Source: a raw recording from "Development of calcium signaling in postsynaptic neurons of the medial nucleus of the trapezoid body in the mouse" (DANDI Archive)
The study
The authors image calcium in neurons of the medial nucleus of the trapezoid body (MNTB), an auditory brainstem relay whose neurons are each driven by a giant glutamatergic synapse, the calyx of Held. Slices come from mice aged one day to three weeks, spanning hearing onset at about day 12, and receive transmitter receptor agonists or trains of electrical stimuli.

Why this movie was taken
It is one of many recordings, not picked for what it shows. NMDA, agonist of NMDA-type glutamate receptors, was applied to a slice from a postnatal day 21 mouse (sex unknown). Application time and dose are not stored. Widefield GCaMP fluorescence brightens as calcium rises. Left: fluorescence at fixed contrast, not corrected for bleaching. Right: dF/F against the first 40 s, with a rough linear bleaching correction fitted up to the last 40 s, so slow or lasting changes may be distorted; black is -4.6%, dark grey no change, white +13.7%. Motion is not corrected: paired light and dark edges suggest movement; horizontal bands or uniform shifts may be optical. The 100 frames, one in two of the raw frames, are about 6 s apart, from 0 to 594.9 s. No scale; orientation may be rotated or mirrored.

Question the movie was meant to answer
Does calcium in MNTB neurons change when NMDA is applied at this age, and if so when, and in which cells?

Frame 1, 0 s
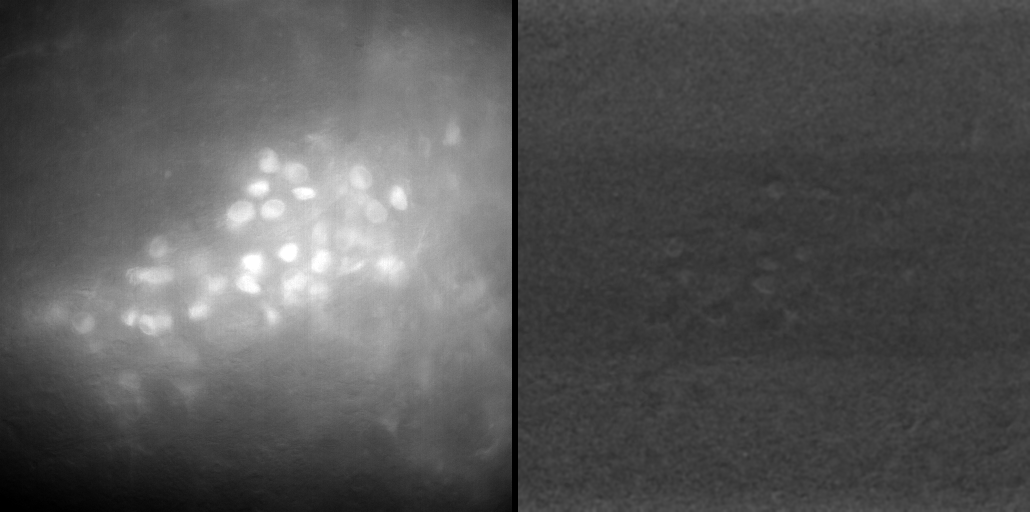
The MNTB principal neurons form a fast inhibitory relay: each round cell body is gripped by a calyx of Held, whose glutamate opens AMPA receptors to drive precisely timed spikes, and the cell in turn releases glycine onto other auditory brainstem nuclei. NMDA receptors also sit on these neurons and admit calcium, but magnesium restrains them near resting voltage. In other work they are reduced around hearing onset [PMC6961283], yet they do not vanish: mature MNTB synapses keep a faster NMDA current, with GluN2C the dominant subunit message [PMC4929335], and GluN2C receptors are less sensitive to magnesium and do not desensitize [PMC6527682]. A day-21 neuron may therefore have fewer receptors yet still answer the agonist. Bath NMDA bypasses the calyx and tests what remains, although depolarization could add calcium through voltage-gated channels, and NMDA could also excite other cells in the slice.

About two to three dozen GCaMP-expressing somata lie in a loose oblique band, compact and round to oval as expected for principal neurons, with hazier cells probably deeper in the slice. They differ greatly in brightness, but this mixes indicator expression, depth and resting calcium, so the brightest cells need not be the most active; a few may be calcium-loaded or damaged by slicing. The dF/F is nearly flat, with only faint cell outlines, so no neuron stands out with a calcium rise. This frame belongs to the reference period, making it a starting point rather than evidence about NMDA.

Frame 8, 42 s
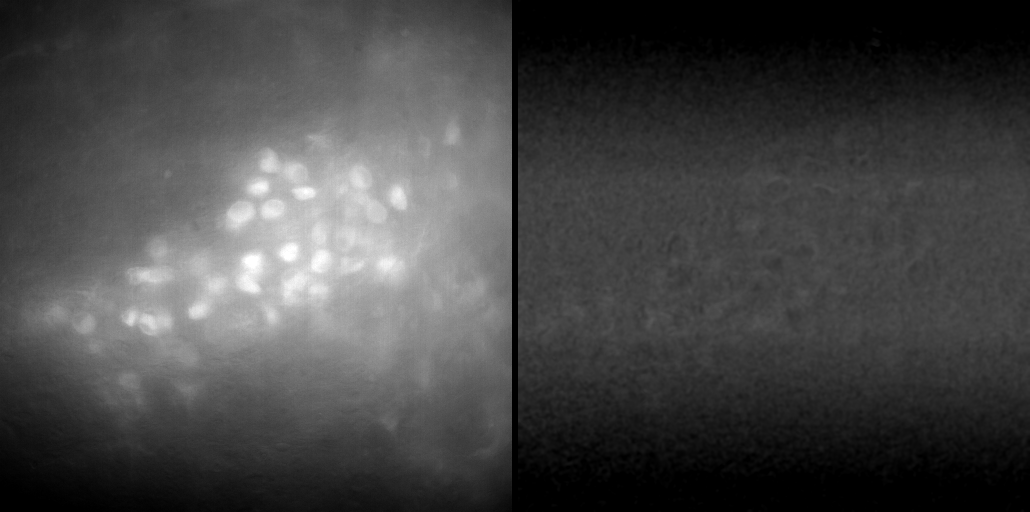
The MNTB neurons hold a steady calcium level through the first 42 s: the same somata keep their relative fluorescence, and none brightens in dF/F. This fits a quiet slice. In vivo, calyces fire spontaneously because the cochlea drives their parent neurons, but slicing removes that drive, and mature principal neurons rarely fire on their own at rest. Brief spikes could still have been missed with samples about 6 s apart, so steady GCaMP excludes a sustained calcium load better than it excludes isolated spikes.

The dark bands in dF/F cross the whole width regardless of cells and come and go between samples, so they are probably optical rather than a calcium fall. A few somata shift from faintly light to faintly dark, which is within reach of bleaching or slight movement. Almost all of this interval is the reference period, and NMDA may not yet have reached the tissue, so the quiet says nothing about NMDA receptor loss.

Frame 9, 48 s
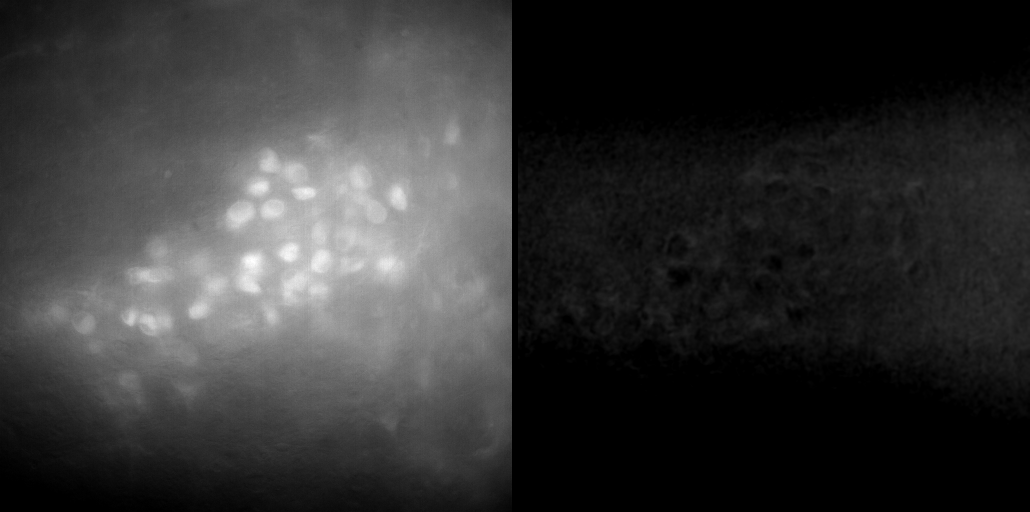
The MNTB neurons still show no calcium rise. Fluorescence instead drops by a few percent within 6 s across nearly the whole slice, including tissue with no bright somata. Neurons emptying calcium would darken as separate cells, so a fall that ignores cell borders and is deepest in broad bands at the field's edges is probably a change in illumination or in the fluid above the slice.

Several principal neurons do look slightly darker than the tissue around them, some with a paler rim. Their shapes and relative brightness hold in the raw fluorescence, so a small focus shift or movement explains this better than calcium extrusion, although a slight fall in somatic calcium cannot be excluded. A solution change could have disturbed the bath, but that is a guess and does not date the arrival of NMDA. The drop could hide a weak rise shared by all the tissue, but a strong response in individual somata should still stand out, and none does.

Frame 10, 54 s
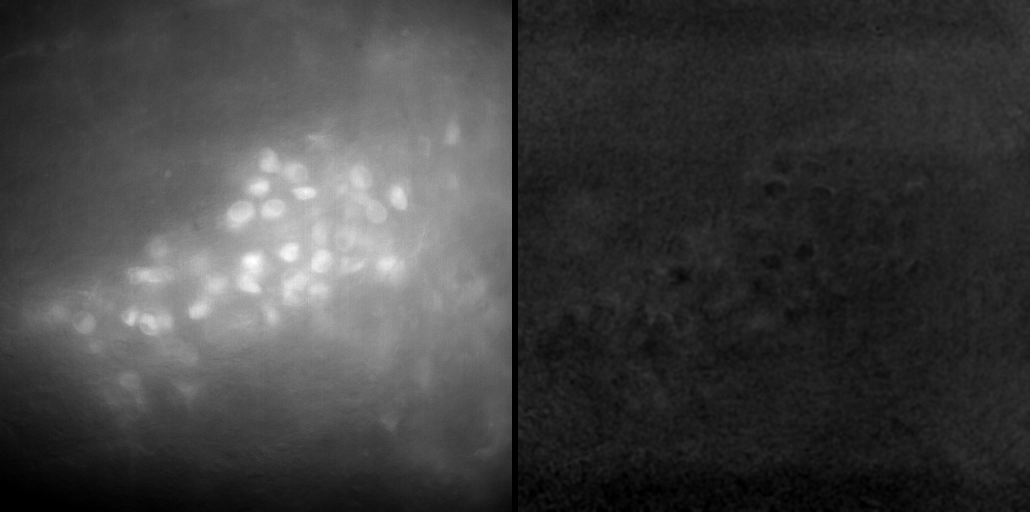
The MNTB neurons still hold their calcium without a rise, and the slice-wide fluorescence loss seen at 48 s reverses only in part. The extra darkening at the slice edges lifts within 6 s, but the middle of the slice, with its principal cells and the tissue between them, stays about 3% below its level at 42 s. A step of similar size in somata and cell-poor tissue alike, with only the edges rebounding, still fits a change in light better than calcium leaving neurons. It does mean that every later dF/F value starts from a slightly lowered floor, so a dark grey cell is not a cell that has lost calcium.

Against this lowered background, several of the same principal neurons remain a little darker than the tissue around them. A few carry a pale crescent along the same side of the soma, the pattern expected if the tissue has shifted slightly or changed focus. Uneven bleaching of indicator-rich somata could add to it, and a small real fall in resting calcium remains possible. NMDA receptor opening should do the reverse, brightening whole somata. No cell does so, but with the drug's arrival unknown, this does not yet show that day-21 neurons are unresponsive.

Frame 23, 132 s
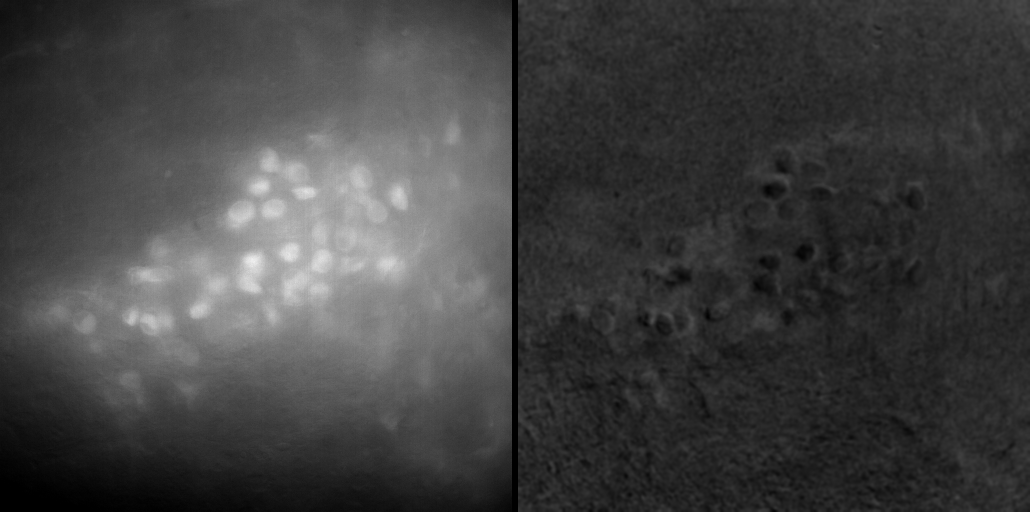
The principal neurons still show no calcium rise by 132 s. Instead, the somatic darkening seen at 54 s deepens gradually and reaches more cells, becoming clearest at the end of the interval. Because it builds over more than a minute and holds through a brief loss of light at the slice edges near 66 s, it is separate from that flicker.

Many dark somata have pale rims or crescents, and the cell-poor tissue beside the nucleus develops fine paired light and dark texture. A slow shift or focus drift of the slice therefore probably contributes much of the change. Some cells darken across the whole soma, which could also reflect bleaching that the correction misses, or a modest fall in resting calcium; these cannot be separated here. A faint pale haze among the somata is too weak and diffuse to assign to activated neurons. If NMDA has arrived, it has not produced a strong calcium load, but its arrival remains unknown.

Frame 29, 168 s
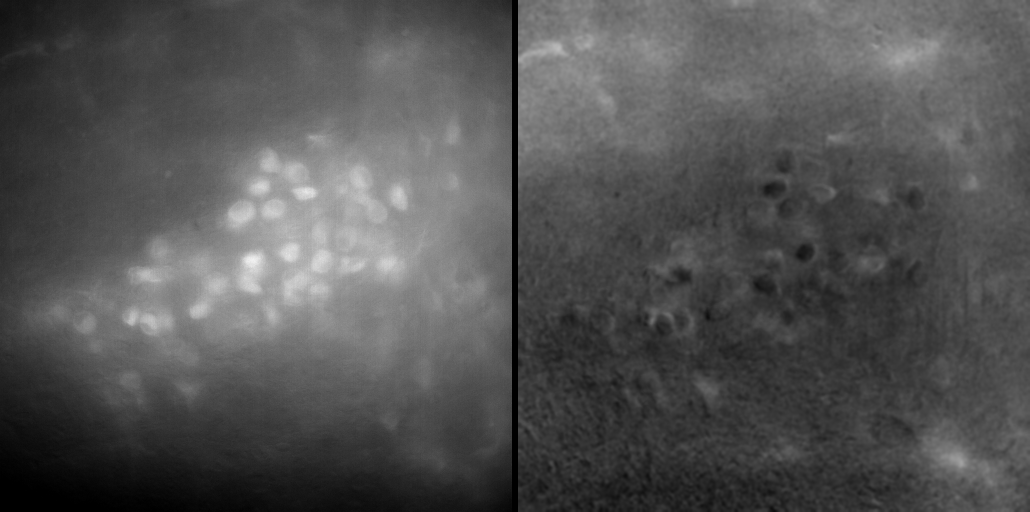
The slice now shows its first convincing calcium rise, starting between 156 and 162 s and stronger at 168 s, probably as NMDA reaches the tissue. It is most obvious outside the principal-cell cluster, where a thin branching process, a diffuse patch on the opposite side and a few small cell-like spots brighten. The edge dimming at 138 s vanished by the next sample, whereas this rise grows and outlines structures, so calcium entry into neurons or their processes fits better than flicker alone, although the broad glow may be partly optical.

Within the MNTB, a few principal cells rise in the same samples. Two of the brightest somata and a hazier one gain about 1% on their surroundings by 162 s and 2% by 168 s, when several others start weakly. In the dF/F image this is easily missed, because they begin darker than baseline after the earlier loss of light. Principal neurons therefore answer within about one sample of the tissue outside, so nothing here shows that they must be driven by it, although direct receptor opening and excitation relayed through other neurons cannot be separated at this speed. Most other bright cells stay dark; they may have few NMDA receptors, receive the drug later, or carry so much resting fluorescence that a small rise is hidden.

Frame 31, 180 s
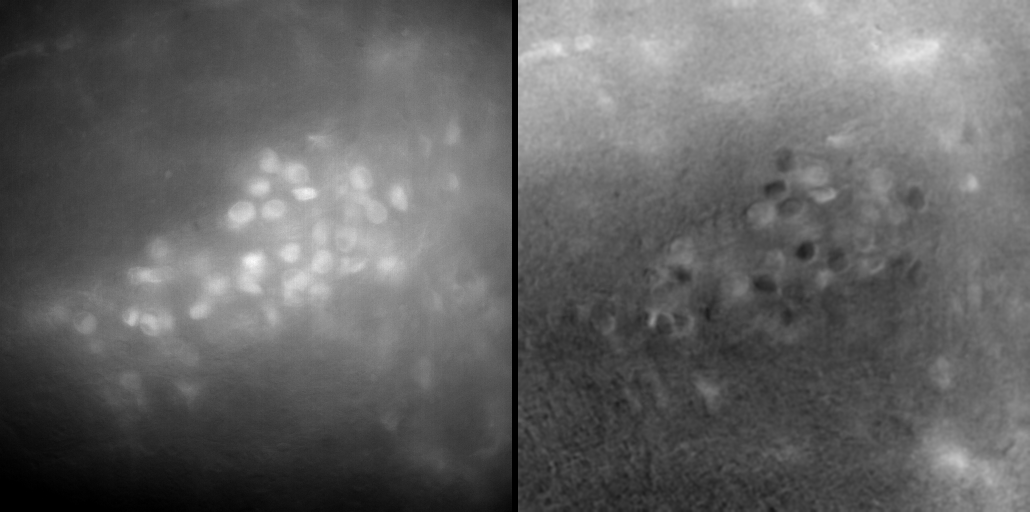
The MNTB principal neurons' calcium rise now spreads through the nucleus. Between 168 and 180 s the first responders climb to about 2 to 3% above their surroundings, and further round cell bodies turn from neutral or slightly dark to pale, mostly toward the broad end but also, more weakly, toward the narrow end. They lighten across the whole soma rather than along one edge, and the slice has barely moved yet, so calcium entry fits better than tissue shift. NMDA receptors evidently persist in some cells at day 21 if the agonist is the cause, with depolarization relieving magnesium block and perhaps opening voltage-gated calcium channels too, although input from other excited neurons could contribute.

The response is patchy: responding somata sit beside neighbours that stay dark. Some of the brightest resting cells are among the responders, so high baseline fluorescence alone does not explain the silent ones; receptor number, drug access or cell health may differ. Some of the silent cells' apparent darkening is relative, because the tissue around them glows more. Tissue outside the cluster, especially along one flank, keeps rising, perhaps from neuronal processes and deeper cells, although the smooth glow may be partly optical.

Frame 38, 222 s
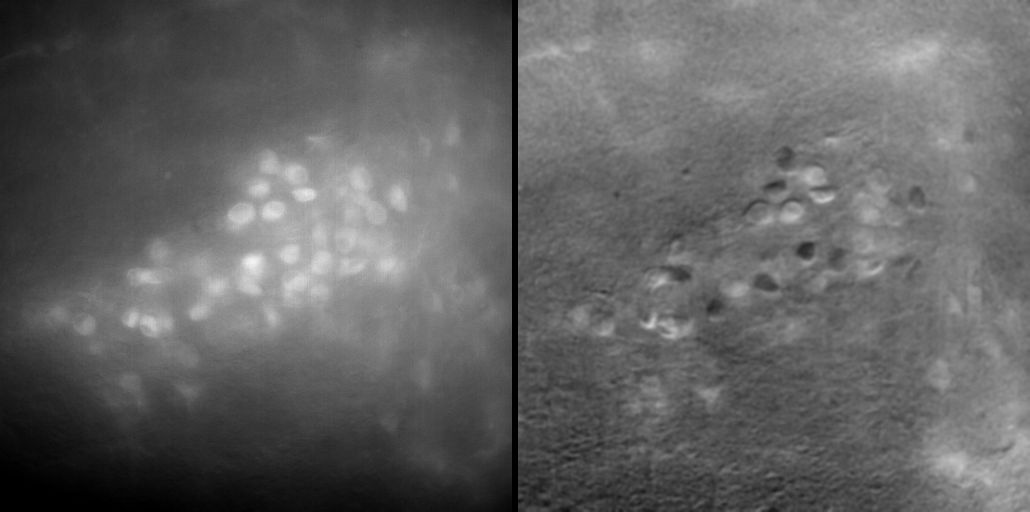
Individual MNTB neurons hold or increase their calcium while the broad glow outside the nucleus fades, so the two signals now separate. The clearest recruit is a principal cell that was dark at 180 s: it turns pale across its soma by 192 s, is brighter at 204 s and stays high, beside a neighbour that was already responding. At least this dark cell was therefore delayed rather than unresponsive, perhaps through slower drug access or gradual relief of magnesium block. Calcium stays up in several early responders, fitting continued NMDA receptor opening with voltage-gated entry possibly adding to it, while one of the earliest already loses about a third of its rise.

Cells toward the narrow end join too: once the slice's movement is allowed for, at least three gain 2 to 3% on their surroundings by 216 to 222 s, one of them abruptly in the last sample, and hazy cells beyond the border lighten. The slice begins to slide steadily at about 180 s, just as calcium rises; cell swelling under NMDA could cause that, but this is a guess. The slide draws dark upper and pale lower edges on many somata. Several bright-resting neurons remain wholly dark; over one of them a pale patch appears at 186 to 192 s and is gone by 204 s. The fading surround could reflect calcium clearance in processes, though its smoothness leaves an optical contribution likely.

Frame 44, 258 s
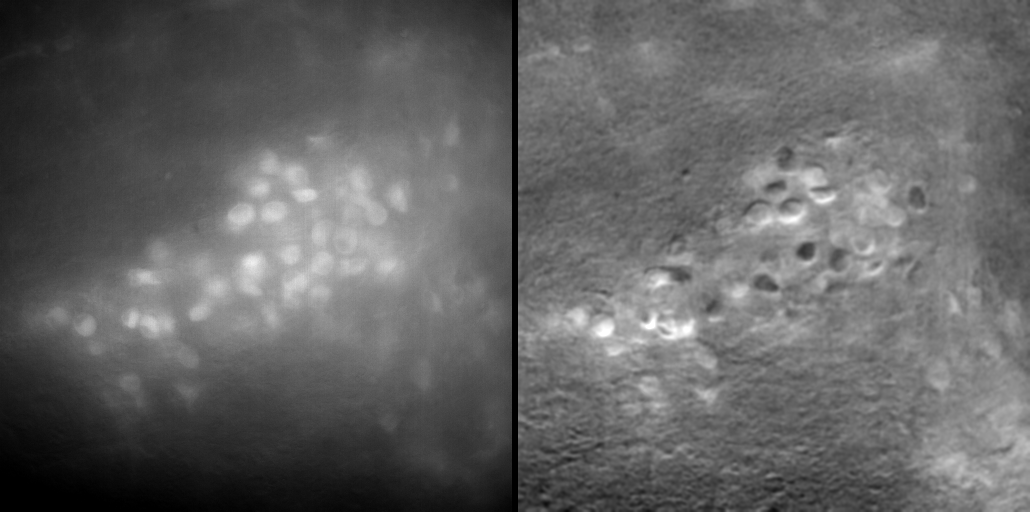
Calcium entry now peaks in neurons at the narrow end of the MNTB, more than a minute after the first somatic responses. One principal cell there, which had shown a smaller rise around 216 s, dips by 234 s and then brightens across its soma from 246 s to about 5% above its surroundings at 252 to 258 s, also visibly in raw fluorescence. A neighbour rises with it, a hazier cell just outside lightens earlier, and another emerges by 258 s. Whole-cell filling on this scale is hard to explain by tissue shift alone. Late onset could reflect slow drug penetration, gradual depolarization relieving magnesium block, or relayed excitation.

Elsewhere the response is turning over rather than simply persisting. The delayed cell seen at 192 to 204 s and some of the first responders at the broad end have lost half or more of their rise by 258 s, while others are still high or rise a second time. Calcium therefore seems to come and go on each cell's own schedule within a shared drug exposure. Several bright-resting neurons stay dark, although one near the narrow end has become much less so. The surrounding glow keeps fading, so the nucleus's response is not simply background light. Dark upper and pale lower edges now mark many somata as the slice slides, which makes the turnover hard to see by eye.

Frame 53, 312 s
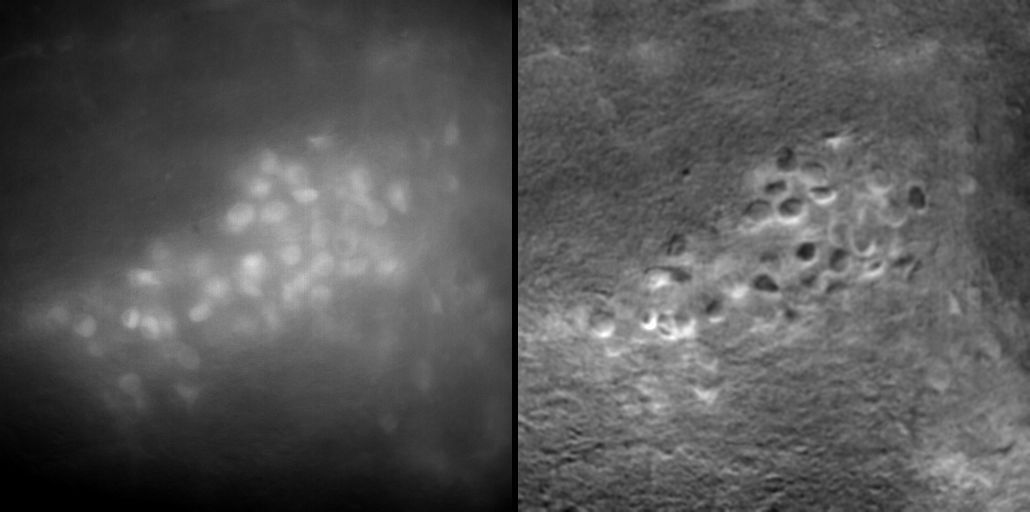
The MNTB response reaches its end stage in this interval: a last few neurons peak, and then the somata shed calcium. Just after 258 s a hazy cell outside the narrow end fills abruptly, peaking at 264 s; a broad-end soma that had already responded rises again to about 3% at 270 s; and the small mid-cluster soma climbs to a second peak near 282 to 288 s. Second rises in single cells fit renewed depolarization or calcium release from stores as well as slow drug access, and the frames cannot choose between them.

After that the decline dominates. The late-recruited principal cell at the narrow end, brightest around 258 s, falls to about half its peak by 312 s, its neighbour faster, and the paired early responders at the broad end drop back toward or below their starting level. Falling NMDA, receptor desensitization or inactivation could each reduce entry, letting membrane pumps, sodium-calcium exchange and intracellular stores clear calcium. The loss looks sharper in dF/F than it is, because the slice has slid and lost some focus, leaving a grey soma with a pale lower edge where calcium is still modestly raised. Bright-resting neurons that stayed dark still show no response.

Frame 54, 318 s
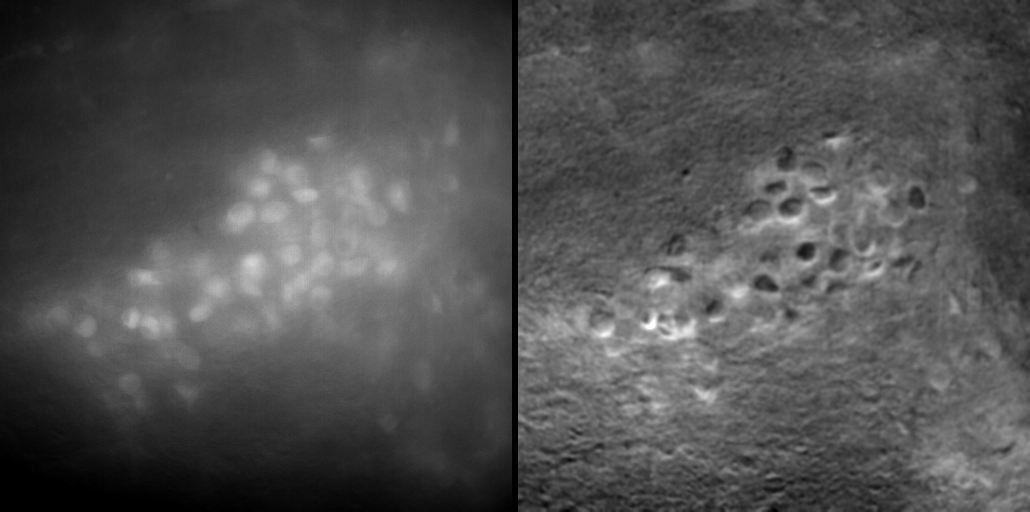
The MNTB neurons hold the same uneven calcium pattern over these 6 s, with no new cell recruited. The late responder at the narrow end looks grey above its pale lower edge, but allowing for the slice's slide its soma as a whole is still about 2% above its surroundings; the small mid-cluster soma remains pale, and the bright-resting neurons stay dark. The decline under way since the last peaks is a few tenths of a percent per 6 s at most, too slow to read from neighbouring samples, so the unchanged picture is no sign that clearance has stopped.

The tissue along two opposite slice edges darkens slightly, regardless of cells, which again fits flicker in the light better than calcium loss. The crescents have barely changed, so the slice remains displaced from its reference position, and the residual calcium in rimmed cells cannot be read from them.

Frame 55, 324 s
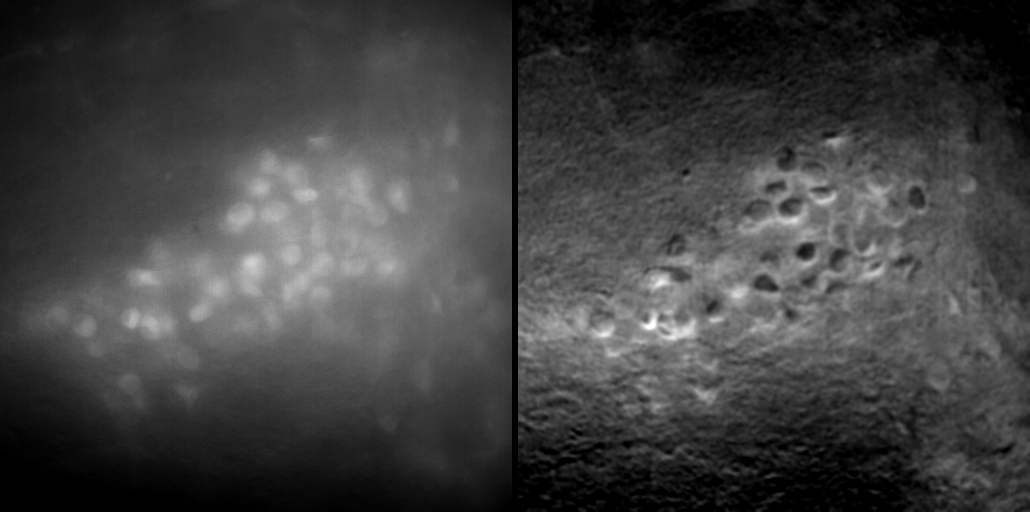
The MNTB neurons keep the same uneven calcium load, and no cell visibly joins or leaves the response over these 6 s. The small mid-cluster soma and the cell outside the narrow end stay pale, the late responder remains grey above its pale edge, and the bright-resting neurons are as dark as before. Any remaining clearance is therefore slow, perhaps because pumps and exchangers nearly match a small residual entry.

The tissue beyond the nucleus darkens much more, deepening the fall that began at 318 s along two opposite slice edges. It forms broad bands that cross cell-poor tissue while the principal cells between them barely change, so uneven light or fluid above the slice explains it better than calcium leaving processes. The diffuse patch on the far flank dims with its surroundings, so its drop here cannot be read as recovery from NMDA.

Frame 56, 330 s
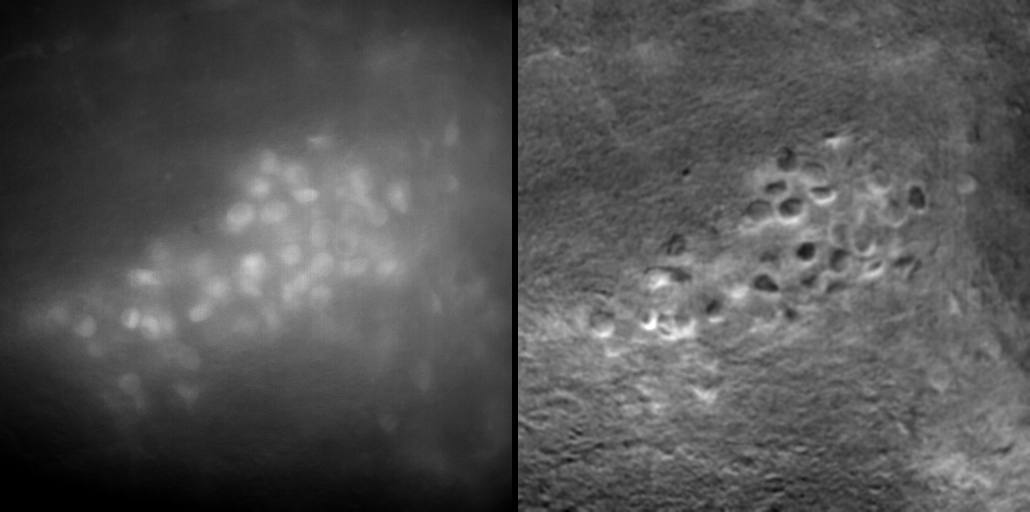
The MNTB neurons again show an uneven calcium load, with no cell recruited over these 6 s. The small mid-cluster soma and the cell outside the narrow end stay pale, the late responder remains grey above its pale edge, and the bright-resting neurons are still dark. Across the three samples since 318 s the picture looks fixed, but the responders as a group slip by a few tenths of a percent against their surroundings while the silent neurons hold level. Slow clearance therefore probably continues beneath a pattern that tissue shift, not calcium, keeps looking constant.

The tissue beyond the nucleus regains most of the brightness it lost by 324 s, along both slice edges at once. Such a rapid, shared rebound past nearly unchanged principal cells supports the optical reading and is not a second NMDA response. A diffuse patch at the far corner keeps the same excess over its neighbours through both the dimming and the rebound; it may hold residual calcium in processes or deep cells.

